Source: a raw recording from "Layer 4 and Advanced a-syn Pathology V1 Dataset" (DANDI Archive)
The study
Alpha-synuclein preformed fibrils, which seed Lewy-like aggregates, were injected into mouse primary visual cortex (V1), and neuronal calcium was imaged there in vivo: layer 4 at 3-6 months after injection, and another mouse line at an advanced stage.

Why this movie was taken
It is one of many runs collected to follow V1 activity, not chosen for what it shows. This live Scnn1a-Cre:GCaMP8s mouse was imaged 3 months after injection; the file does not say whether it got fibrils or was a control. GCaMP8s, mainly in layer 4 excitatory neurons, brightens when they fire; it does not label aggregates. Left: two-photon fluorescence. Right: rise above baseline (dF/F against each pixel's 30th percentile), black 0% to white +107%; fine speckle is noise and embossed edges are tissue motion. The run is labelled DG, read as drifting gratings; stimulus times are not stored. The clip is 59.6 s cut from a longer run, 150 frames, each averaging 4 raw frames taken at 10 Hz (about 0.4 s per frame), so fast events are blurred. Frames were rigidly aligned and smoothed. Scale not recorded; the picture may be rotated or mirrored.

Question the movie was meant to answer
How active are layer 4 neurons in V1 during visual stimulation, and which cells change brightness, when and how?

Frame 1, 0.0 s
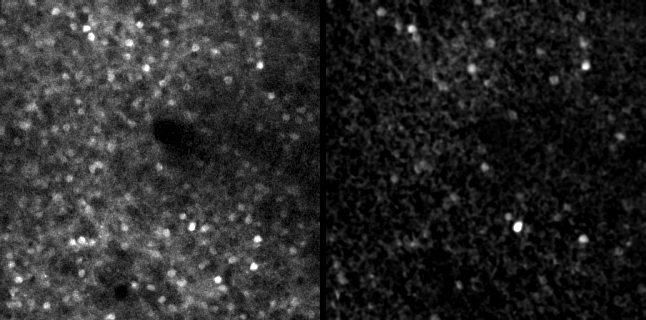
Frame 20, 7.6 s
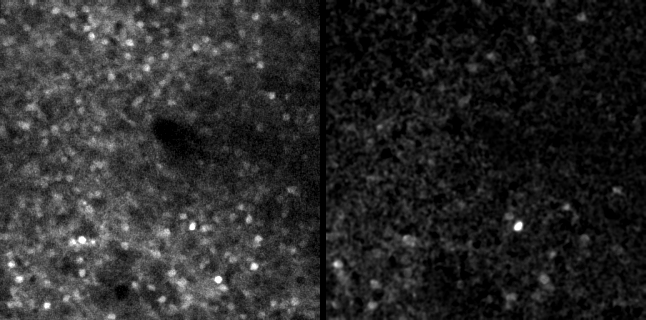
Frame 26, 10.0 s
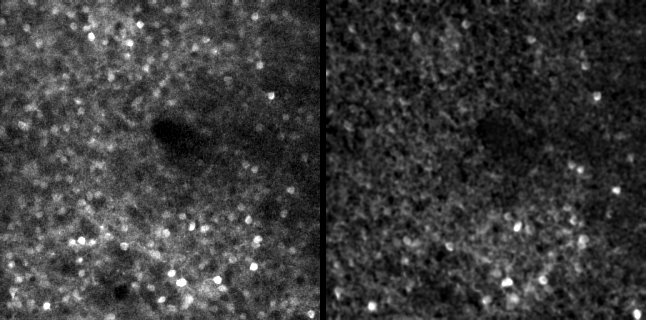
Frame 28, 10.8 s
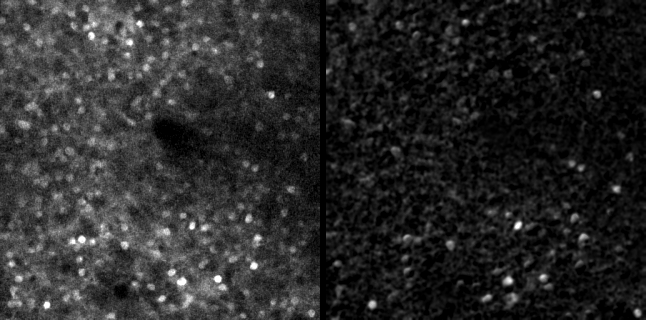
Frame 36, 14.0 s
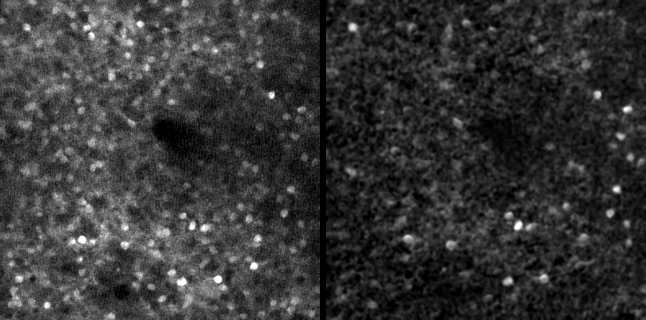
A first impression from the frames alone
Many somatic jumps come early in the 4 s cycle, 1-2 s before the neuropil-like crest. The diffuse signal crests about 2 s into each cycle (10.0, 14.0, 26.0, 30.0, 38.0, 54.0 s). Many abrupt onsets in the notes fall in the first 1.2 s of a cycle instead: 8.4, 12.8, 17.2, 24.4, 28.8, 32.0, 40.0, 48.0, 52.0 and 52.8 s. Others start with the crest (13.6, 29.6, 37.6, 42.0, 53.6 s) and a few late. If a grating drives the rhythm, direct thalamic drive should reach somata and neuropil within a fraction of a second, so a 1-2 s lead needs explaining. Early cells might respond to another stimulus phase, such as a static or grey period or an offset, or local excitation might build slowly toward the crest. The onsets were picked by eye, so this is a hypothesis. It goes beyond the known 4 s rhythm because it concerns the order of events within the cycle.

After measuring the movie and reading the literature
Cell jumps do not lead the diffuse glow
Nerve cells in this mouse's visual cortex seemed to fire a second or two before the surrounding glow peaked every 4 s, but that compares the start of one signal with the peak of another; on average, cells and glow rise together within the 0.4 s frame time.

Layer 4 cells and the diffuse glow around them both follow a 4 s rhythm in this movie. The first reader saw many cells jump early in the cycle, 1-2 s before the glow crests, and asked whether somata lead neuropil. Two deciding tests cannot be run here: the 10 Hz frames and the stimulus log are missing. At 0.4 s resolution I find no such lead.

The rhythm is real: it is the strongest Fourier component of the non-soma signal in 4 of 4 grating movies and 0 of 2 spontaneous ones. Automatic detection gave 131 phase-locked onsets in 100 of 295 ROIs. Some are early: 62 of 131 (47%, interval 31-62%) fall at 0-1.2 s, but a flat spread gives 40%. The commonest bin is 1.6 s. Cells are nearly silent at 2.4-3.2 s.

The lead comes from comparing unlike things. A jump marks when a signal starts rising; a crest marks when it stops. Onsets precede the neuropil crest by 0.75 s but match its rate of rise to 0.04 s (-0.24 to 0.23). Only 1 of 13 cycles shows onsets leading the rise by more than 0.8 s; the median is 0.19 s late. Mean soma and neuropil levels are in phase here and in 2 of 3 other grating movies; mouse 1004 cannot decide. Leftover neuropil in the soma traces could fake this, but onset timing holds under stronger subtraction and in detected events alone. Planted leads of 0.4-1.6 s were read back within 0.05 s.

Evidence against exact equality: onsets lead a deconvolved neuropil by 0.3-0.6 s, although mean soma treated the same way does not. In mouse 1998 onsets lag one measure of the rise by 0.40 s. And 24 onsets at 3.6-0.0 s occur while the glow falls, in 8 of 14 cycles. Their rate (0.57-1.37 per frame) includes this mouse's spontaneous rate, 0.78, and repeat cells keep no preferred phase. Background firing is sufficient; a second stimulus event is not excluded.

The excerpt and averaging matter. Averaging four frames blurs order below 0.4 s but cannot create or hide a 1-2 s lead. Fifteen cycles limit precision. Motion does not track onsets.

The cause, a common visual drive, is inferred. Joint soma and neuropil responses to gratings are known; the nearest paper opened is PMC5519560, then PMC6971207. The record reports no timing and no linked paper was found. Injection status is unknown, so nothing here bears on alpha-synuclein. The early jumps are partly confirmed; the 1-2 s lead is an artefact of mismatched landmarks.

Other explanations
1) Some early cells answer another stimulus phase (grey onset, static period, offset). For: onsets at 3.6-0.0 s without neuropil rise, more frequent than at 2.4-3.2 s. Against: rate interval (0.57-1.37) includes the spontaneous 0.78; 22 repeat cells keep phase no better than shuffle (p=0.33), though 22 is few. Deciding test, alignment to the stimulus log, cannot be run. About 8%. 
2) Local excitation building slowly, somata leading by 1-2 s. For: neuropil climbs from 0.4 to 2.0 s. Against: no lead in population phase, per-cycle or event-only tests. About 2%. A lead under 0.4 s is not tested. 
3) Neuropil subtraction hides a lead or fakes synchrony. Against: onset result unchanged from coefficient 0 to 1.6; flat planted recovery. About 2%. 
4) Motion, noise or repeated frames. Against: checks. About 1%.

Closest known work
Nearest: PMC5519560 (opened at passages), neuropil and somatic responses to moving gratings in mouse V1. Same: both signals follow gratings, neuropil more reliably than single cells; it warns that heavy neuropil contamination can delay the apparent response peak. Differs: layer 2/3, OGB/GCaMP6s; no order within a 4 s cycle in the passages read. 
PMC6971207 (opened at passages): layer 4 Scnn1a-Cre soma and neuropil during phase-reversing gratings. Same: cell class, soma-neuropil comparison. Differs: one-photon endoscope, learning-related opposite amplitude changes. 
PMC8643497 (opened at passages): striatal fibril seeding, cortical hyperactivity. Same: fibril model, derivative-based onset detection. Differs: whisking-related activity, no grating-phase analysis in the passages read. 
Left as new: nothing beyond a measurement that somata and neuropil share phase in this data set.

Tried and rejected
Neuropil coefficients 0-1.6; thresholds 3.5-6 SD; inverted traces; per-cell shift null. Results that went against or did not help: 8% of other folding periods (2.6-6.6 s) gave higher onset R than 4 s in the main movie, so onset locking alone is not sharply period-specific, and spontaneous mouse 1155 also passed the shift test weakly (p=0.049), so that test is lenient. In mouse 1998 onsets came 0.40 s AFTER the positive part of the neuropil rise (0.15-0.65), against exact equality, also against a lead. In the second 1389 run, with only 35 onsets, the best lag was onsets one frame late, r=0.22; its soma-neuropil level difference becomes 1.54 s at over-subtraction of 1.6, when little signal is left. Mouse 1004: 75 inverted events against 181, wide intervals. Deconvolved neuropil vs raw onsets leaves a 0.3-0.6 s lead. Run-time phases differ between runs (1.7-3.3 s), so no stimulus epoch was assigned.

